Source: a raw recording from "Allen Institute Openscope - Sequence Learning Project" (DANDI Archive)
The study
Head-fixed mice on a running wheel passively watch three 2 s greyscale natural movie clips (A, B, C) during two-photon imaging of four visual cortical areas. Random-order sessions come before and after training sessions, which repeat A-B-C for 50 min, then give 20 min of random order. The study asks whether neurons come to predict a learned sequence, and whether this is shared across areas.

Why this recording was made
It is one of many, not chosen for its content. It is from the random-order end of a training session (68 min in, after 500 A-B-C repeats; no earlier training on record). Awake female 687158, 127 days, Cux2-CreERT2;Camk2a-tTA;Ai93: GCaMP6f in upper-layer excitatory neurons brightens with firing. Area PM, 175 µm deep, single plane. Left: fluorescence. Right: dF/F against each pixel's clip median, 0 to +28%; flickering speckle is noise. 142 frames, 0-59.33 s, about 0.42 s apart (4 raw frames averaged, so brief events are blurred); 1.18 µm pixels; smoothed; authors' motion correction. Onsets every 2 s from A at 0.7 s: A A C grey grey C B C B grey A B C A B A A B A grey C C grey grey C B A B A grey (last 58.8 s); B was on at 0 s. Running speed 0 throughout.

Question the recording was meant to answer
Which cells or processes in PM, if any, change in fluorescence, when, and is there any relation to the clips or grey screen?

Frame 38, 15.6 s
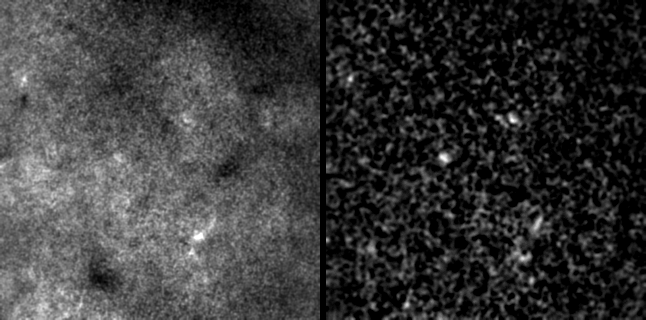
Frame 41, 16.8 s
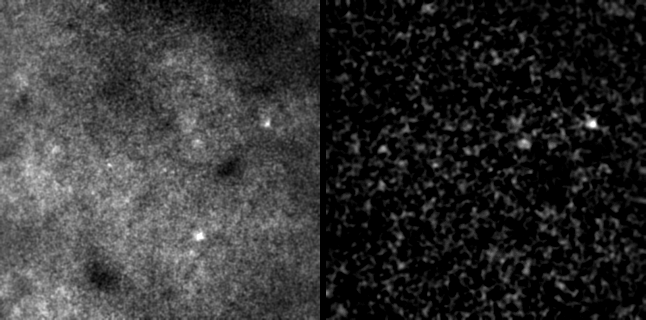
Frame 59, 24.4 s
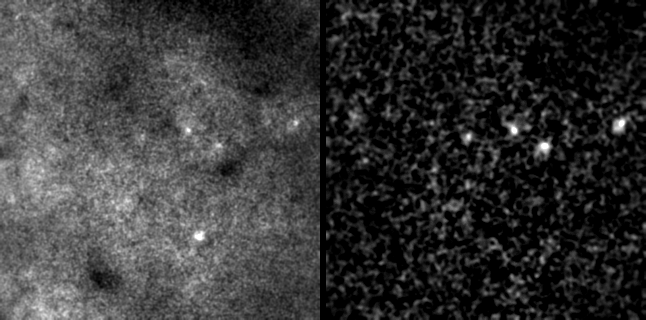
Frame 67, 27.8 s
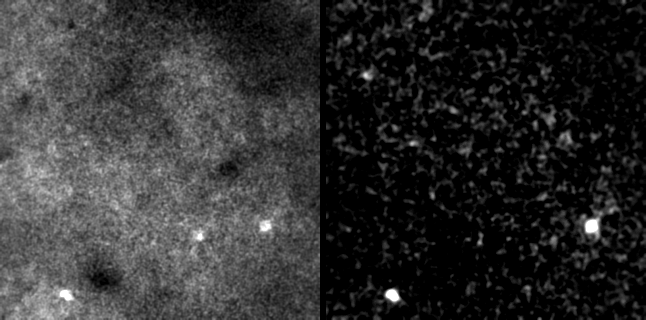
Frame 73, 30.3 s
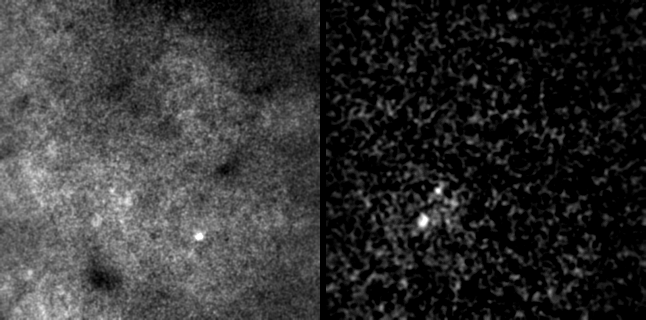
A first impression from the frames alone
By chance the random order replays the trained sequence A-B-C-A-B (20.7-30.7 s), and several otherwise clip-locked cells are silent in it. Onset list: 20.7 A, 22.7 B, 24.7 C, 26.7 A, 28.7 B, the longest run in trained order here. Seen and noted: the vessel-side late-B body misses both Bs of this run but fires in the Bs at 12.7, 16.7, 34.7 and 54.7 s. The mid-field C neuron misses this C but responds in five of the other six. Other late-B cells fire instead (24.4 and 30.3 s). Inference: this is the direction expected if predicted clips suppress some neurons. Against a global effect, the A neuron and the early-B site do respond within the run. Both cells also fail elsewhere (B at 50.7 s, C at 4.7 s), so coincidence or a passing state or gaze change is quite possible.

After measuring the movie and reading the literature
Missed responses during a chance A-B-C run
When the random order happened to replay the trained film sequence, 7 of 12 small bodies examined gave no clear response to their clip, but all six of the silent B and C bodies also fail elsewhere and all six answer their clip at least once straight after its usual predecessor, so this is more likely ordinary shared variability than learned suppression.

The tests that would settle this could not be run: the 500 ordered repeats, other chance runs after training, and pupil or gaze are not in these excerpts. What follows rests on one run in one minute of PM.

The run is real. Small bodies in PM respond at set moments of a clip: the mid-field body 1-1.4 s into C, the one beside the small vessel about 1.5 s into B. Both fall quiet in the run, the C body at 4% against 15-57% in the five Cs it answers, the B body at 10% (faint glow) and 6% against 16-63%. The silence is wider than the reader saw: 7 of 12 bodies I measured give no clear response, including 4 of 4 C bodies.

Learned suppression still fits poorly. All six silent B and C bodies also fail out of order, at B 50.8 s or C 4.8 s. All six answer at least once straight after the trained predecessor: the C bodies at 14.8 s, one only weakly, and the B bodies at 34.8 and 54.8 s. In the run, A at 26.8 s, which has the longest trained history, drives 3 of 4 A bodies, and two B bodies respond. Three of the reader's substitute cells fire strongly in one B only.

Three results lean the other way. Strict run-blind selection gives 1 of 8 hits inside and 26 of 40 outside, p=0.024, although 16 settings span 0.013-0.39. C at 24.8 s is silent in 4 of 4 C bodies. And ordered transitions give slightly weaker responses in five of six movies, pooled p=0.14, or 0.08 without this movie. The untrained mouse shows as large a drop, so this lean need not reflect learning. Misses are correlated between bodies (0.53-0.61), so neighbouring trials are not independent, and an unpredicted opening stretch, B-A-A-C, is almost as poor (2 of 14).

Processing: four raw frames are averaged, so a single brief spike could be diluted below threshold, and 'silent' means no response as large as usual. Normal responses last one to three displayed frames at 15-63%, so averaging would not erase one of usual size (inference). Single-plane imaging and small bodies leave cell identity uncertain, and bodies with shared misses may belong to one neuron. The one-minute excerpt is the main limit.

My account, about 85%, is gain variability of sparse movie episodes, partly shared, as reported in mouse visual cortex (PMC8397750, PMC4534383). Gain, arousal or gaze as the cause is inferred, not measured. Suppression tied to longer runs stays possible at about 7%. No paper on this dataset was found.

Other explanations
1. Suppression by a longer trained history (A-B before C, and so on): about 8%. For: 4 of 4 C bodies and both late-B bodies quiet, p 0.013-0.39 by setting. Against: A at 26.8 s, preceded by A-B-C, drives 3 of 4 A bodies; B at 22.8 s had only A before it, just like the answered Bs at 34.8 and 54.8 s; the same bodies miss out-of-order clips.
2. Suppression by the immediate predecessor: about 3%. Main movie ordered vs other residual +0.02 vs 0.00 (p=0.53). Against my reading: five other movies all lower, pooled -0.11, p=0.08; but the untrained movie has a drop as large (-0.14, p=0.21), so learning is not needed.
3. A passing arousal or gaze change at about 23-31 s: a form of the preferred account, not separable here. Running was 0; no pupil or gaze. A simple global lapse is contradicted by the 5 of 12 bodies that responded.
4. Focus, motion, or processing artefact: about 2%. Field stable; see full report for averaging.
5. Stimulus history other than learning (what clip preceded, low-level adaptation): about 2% as the main cause; not separately tested beyond first-order transitions.

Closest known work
NEAREST: PMC8397750 (opened, passages; Xia et al. 2021): mouse V1 L2/3 responses to repeated movie clips are sparse episodes, precise in time and unstable in gain, with high trial-to-trial variability. Same: timed clip-locked episodes whose size varies by repeat. Differs: V1, GCaMP6s, focus on weeks, no trained clip order. Left as new: only that such misses happened to coincide with one trained-order run in PM.
PMC4534383 (opened, passages): trial-to-trial variability shared across visual neurons by multiplicative and additive factors, awake mouse included. Differs: electrophysiology, gratings, V1.
PMC10849505 (opened, passages): multi-day ABCD grating training with ABBD/ACBD violations in mouse V1 L2/3; closest to the reader's interpretation. Differs: V1, 250 ms gratings, days of training.
PMC12803279 (opened, passages): global context in V1; enhanced response to an unadapted global deviant, while a predictable B was not different from its random control. Differs: gratings, oddball design.

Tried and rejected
Rejected: focus, motion or brightness loss; responses hidden by peak picking, since window means also show the misses; general silence in the run, since 5 of 12 bodies respond and active-ROI counts are 6 and 3 for the run's Bs against 2-7, 6 (tied highest) for its A, but only 1 for its C (tied lowest, with 42.8 s). Not robust: strict-selection p=0.024. Not significant: first-order transition, six movies singly or pooled (p=0.14; five others p=0.08). Could not be run: ordered 50 min block, other chance runs after training, pupil and gaze; these are the tests that would settle it. Separated: mid-field C body and the late-B body 11 px (13 um) below it.

